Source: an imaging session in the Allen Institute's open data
# A motor cortex neuron clears a suddenly raised bar within one trial

Five minutes into this session, the task became harder without any change to its settings. A mouse was earning water by activating one neuron in its motor cortex. Then the zero level of the microscope's signal slipped, and the neuron had to climb half as far again to have any effect. Ten seconds later it produced one of its two tallest bursts of the session. Its bursts stayed enlarged to the end, while none of 18 neighbouring cells grew appreciably.

This apparent accident suggests how quickly cortex can adjust the output of one cell, and it offers clues to how. The bursts grew taller with little change of shape. They rise while the animal is still and the other cells are quiet, and they turn downward just as those cells wake up. All measurements below come from one conditioned neuron, in one mouse, on one day.

## The circuit and the task

The upper layers of motor cortex contain excitatory neurons that excite one another, share local inhibition, receive input from sensory cortex and thalamus, and feed the deeper output layers. A brain-computer interface gives one of them a known job: the experimenter connects its activity directly to an outcome.

The mouse was an eight-month-old male whose excitatory neurons made the calcium indicator GCaMP6s. It sat head-fixed in a tube while 19 hand-picked cells were imaged about 19 times a second, 125 µm deep in primary motor cortex, near the top of layer 2/3. A tone opened each trial. Whenever the "conditioned neuron" was brighter than a fixed threshold, a water port stepped towards the mouse, faster for brighter signals. Nine steps covered the 6 mm. If the port arrived within 10 seconds, a lick released water. The 18 "neighbours" lay at unknown distances from the conditioned neuron, in a field 0.7 mm across.

From other work with this task, it is known that mice raise the chosen cell's activity over tens of trials, that the change is sparse, and that brief bursts do most of the work (Daie and colleagues, 2026, bioRxiv preprint). Here the task began easy. The mouse won all 11 warm-up trials, and for the next five minutes the signal, noise included, lay above the threshold 22% of the time. The animal's earlier training is unknown. In the main run of 126 trials and 21 minutes, the port arrived 97 times and the mouse drank 95 times. Port steps followed the conditioned neuron by about 0.2 s, and that cell's signal alone accounts for the outcome of 121 trials.

Activity is given in the detector's own units, because the shifting zero makes percentage changes in brightness meaningless. For scale, the threshold began 39 units above the neuron's resting level. A "burst" here is a calcium surge of at least 45 units, typically a second wide. Spikes were not recorded.

## The neuron's bursts grew abruptly

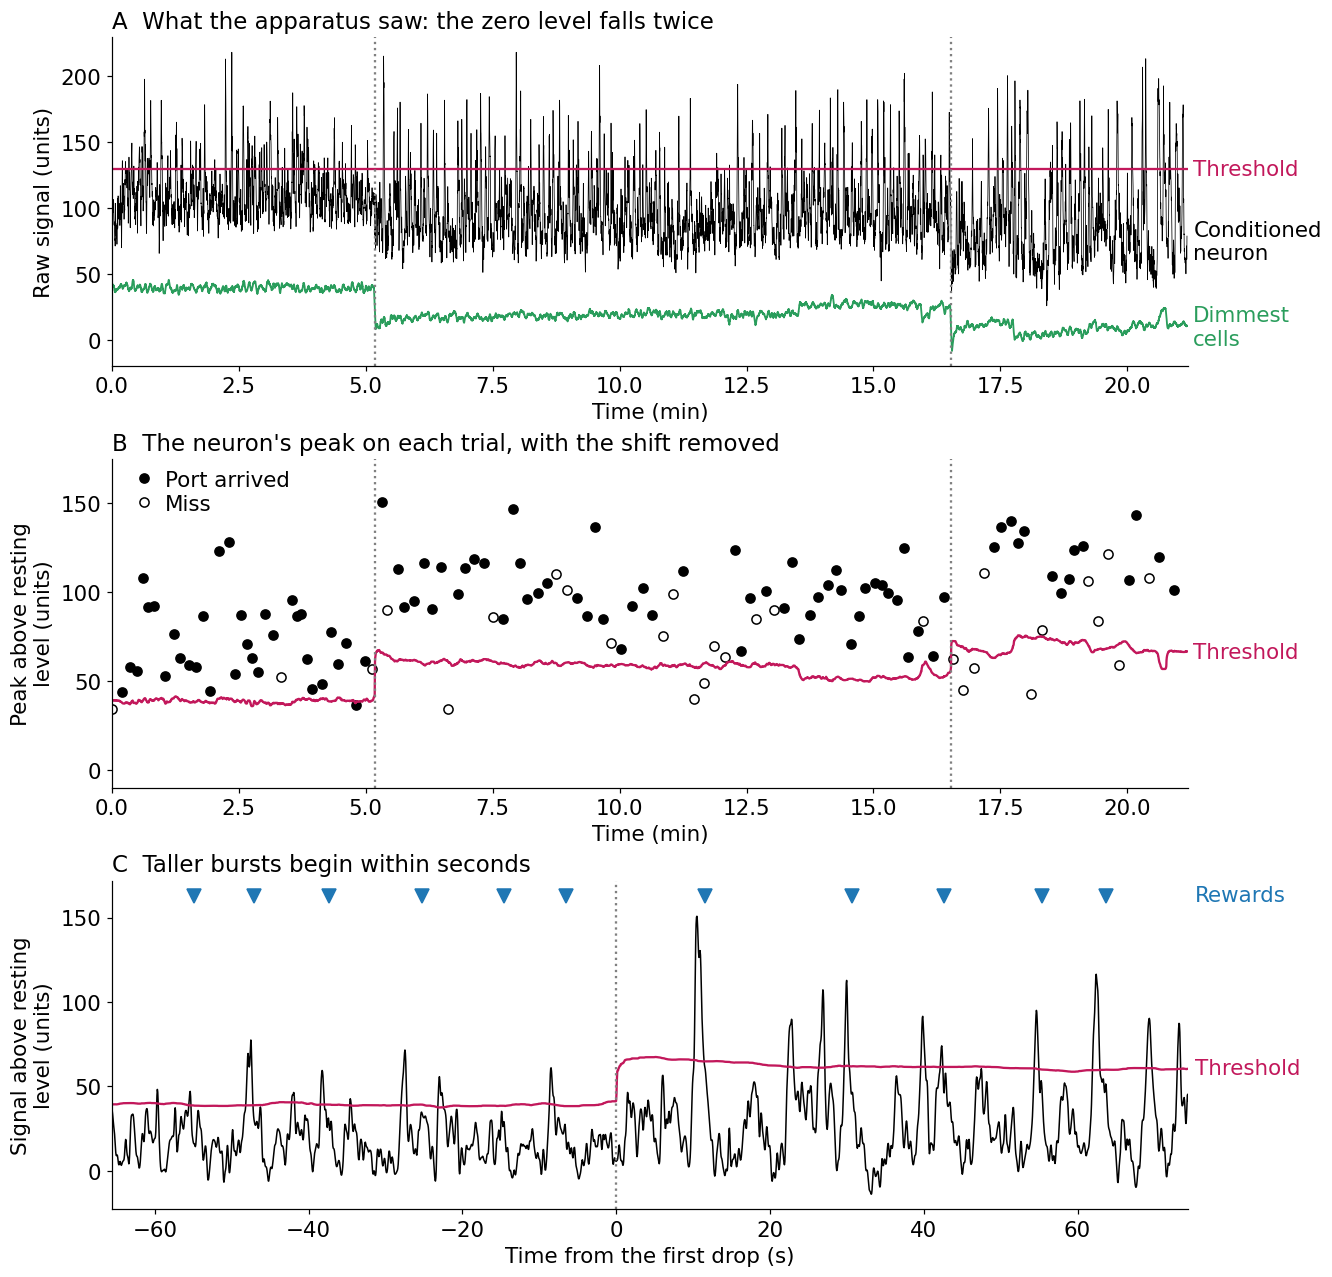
At 5.2 minutes, every cell's resting signal fell by about 23 units at once (panel A). Bright and dim cells lost nearly the same amount, and the frame-to-frame noise did not change. That pattern points to an electronic offset, since a loss of light would have cost bright cells more and reduced the noise. The threshold stayed where it was, so the neuron's climb grew from 39 units to about 59. A second drop at 16.5 minutes took it to about 68.

Before the first drop, the neuron showed no sign of growing. Its peak on each trial had a median of 63 units and no trend over 35 trials (panel B). The trial in which the drop occurred was a miss. On the next trial, 10.5 s after the drop and before any further reward, the neuron reached 151 units (panel C). The median peak was 62 units over the 15 trials before the drop and 99 over the 15 after it (p < 0.001).

The change was a jump. The best single dividing point in the first 101 trials falls at the first full trial after the drop, give or take a few trials, and a jump there explains 23% of the variation in peak height, against 9% for a steady rise. Longer trials offer more chances for a tall peak, but that is not the reason: in fixed 10-second windows, the median peak rose from 66 to 102 units between the two minutes before and the two minutes after.

The second drop gave a less clear result. The mouse missed four trials in a row, and the neuron took about 45 s to exceed 100 units again. The median peak for the remaining trials was 108 units, but the change across this drop was not significant (p = 0.25).

The first enlarged burst cannot have been taught by a reward under the new conditions, because there had been none. It probably drew on a capacity the circuit already had. The neuron had exceeded 100 units three times in the easy period.

## Only one of the 19 cells grew, and it saved trials

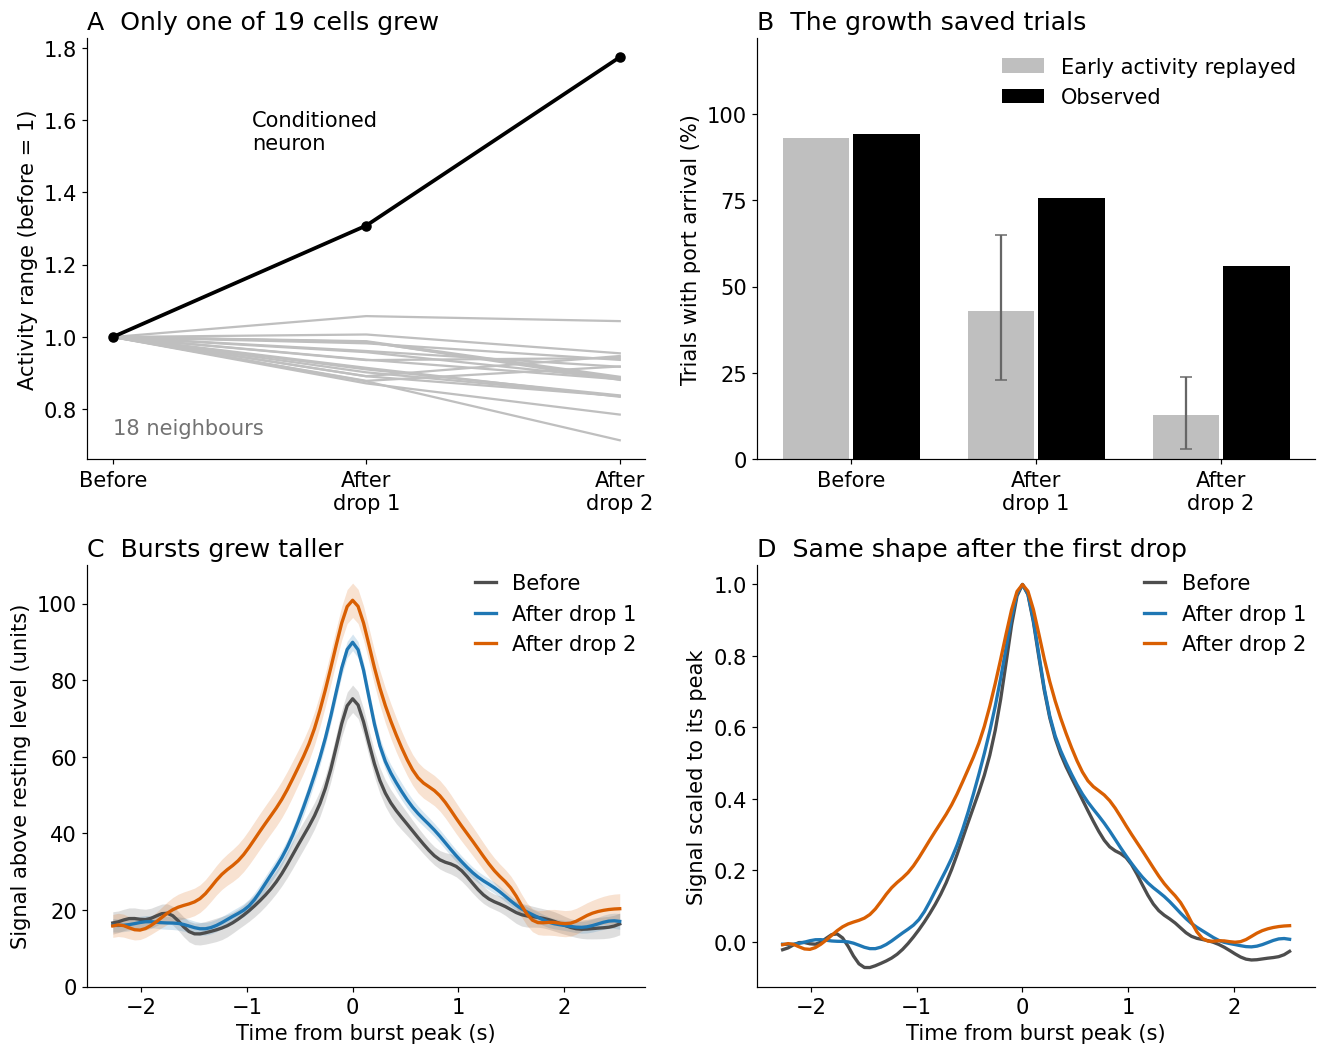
The conditioned neuron's working range, from its resting level to the level it exceeded 5% of the time, grew by 31% after the first drop and stood 78% above its starting value after the second (panel A). The typical neighbour's range shrank by 7% and 11%. No neighbour gained more than about 5%. One bright neighbour that responded to drinking gave almost the same average response in all three periods: 34, 35 and 38 units.

A rise in detector gain, in background fluorescence or in general excitability should have lifted these cells too. A change of focus is also unlikely, because the conditioned neuron's resting brightness held steady across the first drop once the shared offset is allowed for, and its burst height did not follow the estimated imaging depth.

The extra activity mattered (panel B). A simulated replay of the neuron's early pattern brings the port in on about 43% of trials after the first drop (95% range 23–65%) and 13% after the second (3–24%). It actually arrived on 76% and 56%. The rescue was partial. Arrivals had been 94% at first, and the mouse's income fell from 6.4 rewards a minute to 4.4 and then 2.6. A reader of the success rate alone would conclude that the animal got worse, during the very period in which the neuron was doing more.

One plausible mechanism is an input that favours this neuron, perhaps shared with a small group of partners. Daie and colleagues found that learning in this task alters local connections, which could build such a route. The 18 neighbours here are too few to exclude partners, and most had weaker signals than the conditioned neuron.

## Bursts became taller while the baseline stayed put

A neuron could meet a higher threshold by staying more active all the time, by bursting more often, or by making each burst bigger. This one mainly did the last. Its median level barely moved across the three periods, at 17, 20 and 20 units. It burst 8.8, 11.2 and 8.8 times a minute. Bursts taller than 100 units, however, went from 0.6 to 2.4 to 4.5 a minute.

After the first drop, the bursts were essentially scaled-up copies of the early ones (panels C and D above). Among bursts that passed 55 units, the median height rose from 71 to 90 units, while the width at half height stayed at 1.2 s. They spent longer above any fixed level, 1.3 s above 40 units against 1.0 s before, but no longer than early bursts of the same height. After the second drop the median height was 107 units and the average burst looked broader, although the rise in median width, to 1.4 s, was not significant (p = 0.16).

The indicator accumulates the calcium from successive spikes, so a taller signal of the same width most simply means more spikes packed into about the same time. The circuit therefore probably changed how hard the neuron fires during a burst more than how long. The indicator is slow, and a slight lengthening of the firing could have been missed.

## The neuron bursts in stillness, and its neighbours come afterwards

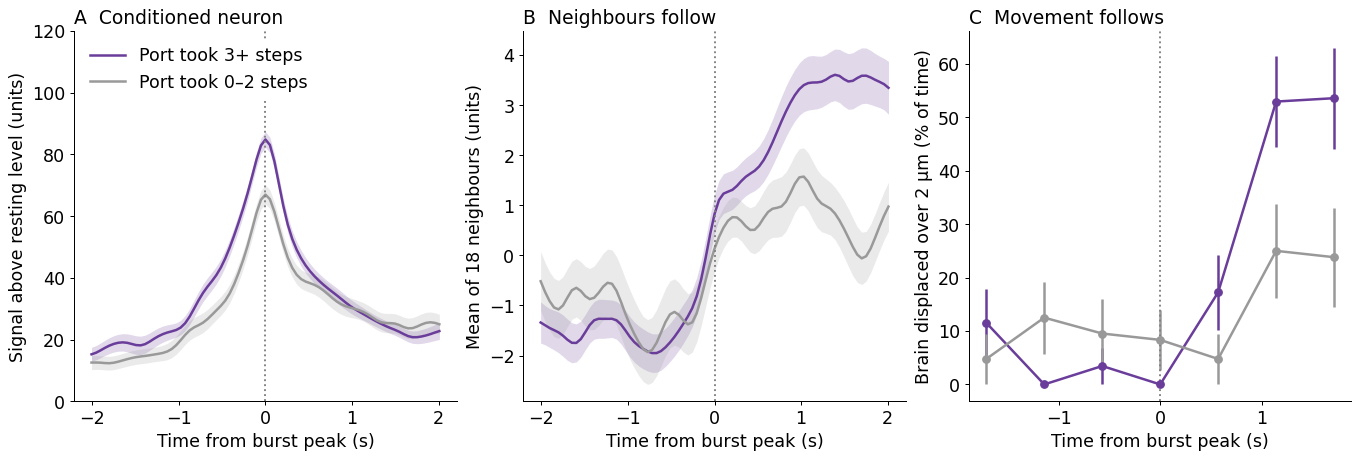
One easy way to control a motor cortex neuron would be to make a vigorous movement that recruits it along with many others. This neuron behaved in the opposite way. There was no running wheel, but small shifts of the brain, measured about once a second, reveal movement: during licking, the tissue was displaced by about 4 µm.

Consider 79 sizeable bursts with no lick within two seconds. While they were rising, the brain was displaced by more than 2 µm in only 2 of 80 measurements. At random lick-free moments the figure was 16%. Including the bursts near licks hardly changes this, giving 6 of 140. About a second before the peak, 16 of the 18 neighbours were slightly below their usual level. Around the peak, the conditioned neuron was 52 units above its own usual level and the average neighbour was within about a unit of its own. The bursts are therefore very unlikely to be motion artefacts or shared background.

The neighbours climbed just as the burst crested (panel B). In the following second, 16 of 18 were above their usual level, by about 2 units on average. The mouse often moved next, with the brain displaced in 39% of measurements taken 0.6–1.8 s after the peak.

That movement depended on what the burst had achieved (panel C). Among all lick-free bursts, it followed 32 of the 63 that advanced the port three or more steps, and 8 of the 45 that advanced it less. With both considered together, the number of steps predicted movement and the height of the burst did not. The neighbours' rise was also about twice as large after the effective bursts. It did not require the port, however: they climbed 2.4 units from their earlier level after 25 bursts that produced no step at all.

The probable sequence is that the neuron fires, the port moves, and the mouse notices and reacts, adding to a rise in the surrounding cortex that follows bursts anyway. The reaction could include tongue movements that fall short of the port. A small or sustained muscle contraction during the burst itself would have gone undetected.

## The neighbours peak around the reward in a loose order

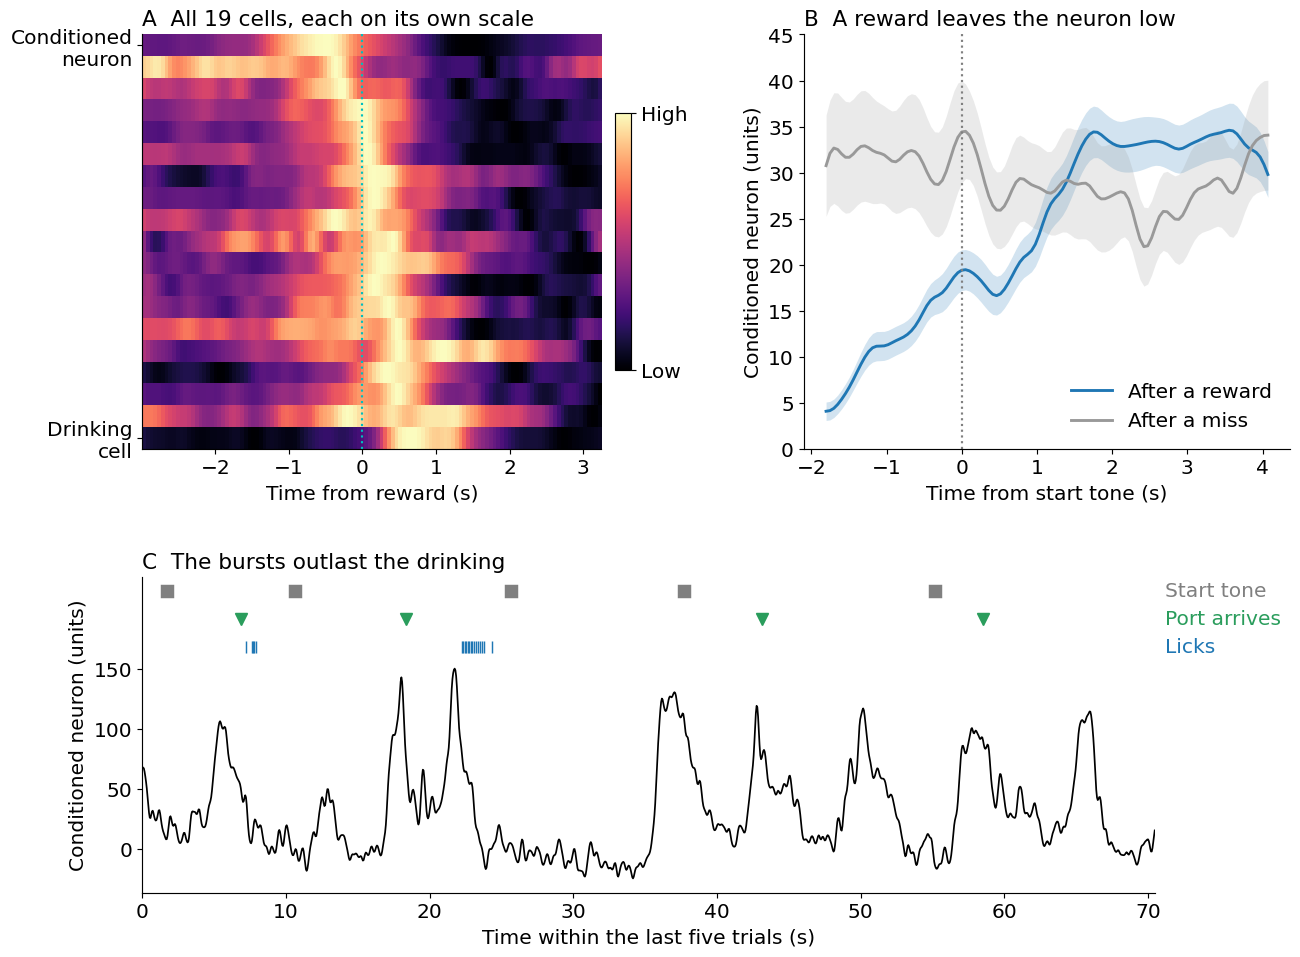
The neighbours were mostly concerned with the end of the trial. Sixteen of 18 rose around the reward, beyond what randomly shifted reward times produce, and many began before the water came. The conditioned neuron peaked 0.6 s before the water, as the task more or less requires. Fifteen neighbours peaked between the moment of reward and 0.7 s after it. Their average order repeated between alternate trials (rank correlation 0.69); panel A shows one half of the trials in the order set by the other half. The responses overlapped heavily, and single trials, which are noisy, followed the order only weakly (0.28). Ten neighbours then fell below their earlier level, 1.5–3 s after the reward.

The last to peak was the "drinking cell", which rose by 43 units at its height. It was 25 units above its usual level when the brain was displaced during licking, but only 3 units above during displacements without licking. Its signal thus belongs to licking or to the water, and tissue movement does not explain it.

The order probably follows the action: sensing the port, reaching with the tongue, then drinking. These events were too close to separate, since the mouse typically collected the water 0.1 s after the port arrived. The weaker cells deserve caution. Their shared rise and dip could include light from surrounding fibres, movement or changes in blood volume.

## A reward quiets the neuron into the next trial

Two to four seconds after a rewarded burst, the conditioned neuron averaged 11 units, against 24 after an unrewarded burst (p < 0.001). Rewarded bursts were taller, but the difference remained among tall bursts alone, at 9 against 21 units. So the lull is more than recovery from having fired.

It outlasted the licking, which typically ended 1.3 s after the water, and carried into the next trial (panel B). In the second before the tone, the neuron stood at 15 units after a reward and 31 after a miss (p = 0.007), a gap that remained when the brain had settled back into place. The difference was gone about a second and a half into the trial. After a miss the neuron stayed active through the interval, when the port could not respond, and the tone added nothing. This head start did not help. After the first drop, the port arrived on 56% of trials that followed a miss and 76% of those that followed a reward (p = 0.08).

The cell therefore does not need the tone to be active. Its climb after a reward could be either recovery or a response to the tone, which always came about 3.4 s after the water. It behaves like a cell that is active during waiting and is interrupted by drinking, perhaps through local inhibition recruited by the reward-time activity.

The neighbours did mark the start of a trial, but only after a reward. Seventeen of 18 stepped up then, by 1.7 units on average, mostly climbing out of their dip. The clearest rose by 3.4 units, and fell by 1.8 after a miss. So widely shared a step may be a background signal from surrounding fibres, perhaps a response to the port's withdrawal, which comes just before the tone and is longest after a success.

## The bursts outlasted the drinking

Four trials from the end, the mouse left the port waiting for 3.9 s before it licked. On the last two trials, the neuron brought the port in within 5.4 and 3.3 s, and the mouse did not lick at all in the ten seconds allowed (panel C). The large brain shifts that accompany licking were absent too, so a faulty lick sensor is unlikely.

The neuron nevertheless produced four bursts of 101–120 units during those trials, two of them long after the port had arrived. In the half minute after the task was stopped, it gave four smaller ones, of 64–86 units.

Two trials are an anecdote, but they show that large bursts can occur without any attempt to collect the water. The bursting may have become habitual. Alternatively, a sated, motionless mouse may be in just the state this cell prefers. That possibility weakens the case that the late growth was an answer to the second drop. It explains the abrupt first jump much less well, because the mouse was still drinking eagerly then.

## What might set the size of a burst

In this session, one superficial excitatory neuron enlarged its bursts within a trial or so of a raised demand, and kept them enlarged for a quarter of an hour, without carrying its recorded neighbours along. Other work shows that mice can meet escalating demands on the pooled activity of motor cortex, and that a basal ganglia pathway influences how far they persist (Zhang and colleagues, 2023, Journal of Physiology).

My guess is that the mouse already had a way to drive this neuron, and drove it harder when the port stopped answering. That would account for the speed of the change and for taller bursts of the same shape, with no need for synapses to change in ten seconds. The stronger drive seems to have persisted. When the zero level recovered by about 7 units at 13.5 minutes, the bursts did not shrink: the median peak went from 87 to 97 units, and the mouse won 18 of 19 trials.

A more passive explanation is that each burst runs until the port moves and the animal reacts, so that a higher threshold automatically lets it grow. The timing of the neighbours fits that idea, but little else does. The bursts did not widen after the first drop. Ten sizeable bursts after that drop peaked between trials, when the port could not answer, and they were of ordinary height, with a median of 95 units against 91 for the rest.

The drop was not a planned manipulation, and because its cause is unknown, something the mouse did could conceivably have changed both the electronics and the neuron. Raising the threshold at randomly chosen times would show whether the jump is really an answer to the demand. Delaying the port on single trials would then separate the two explanations: if feedback ends the burst, those bursts should grow on the spot.

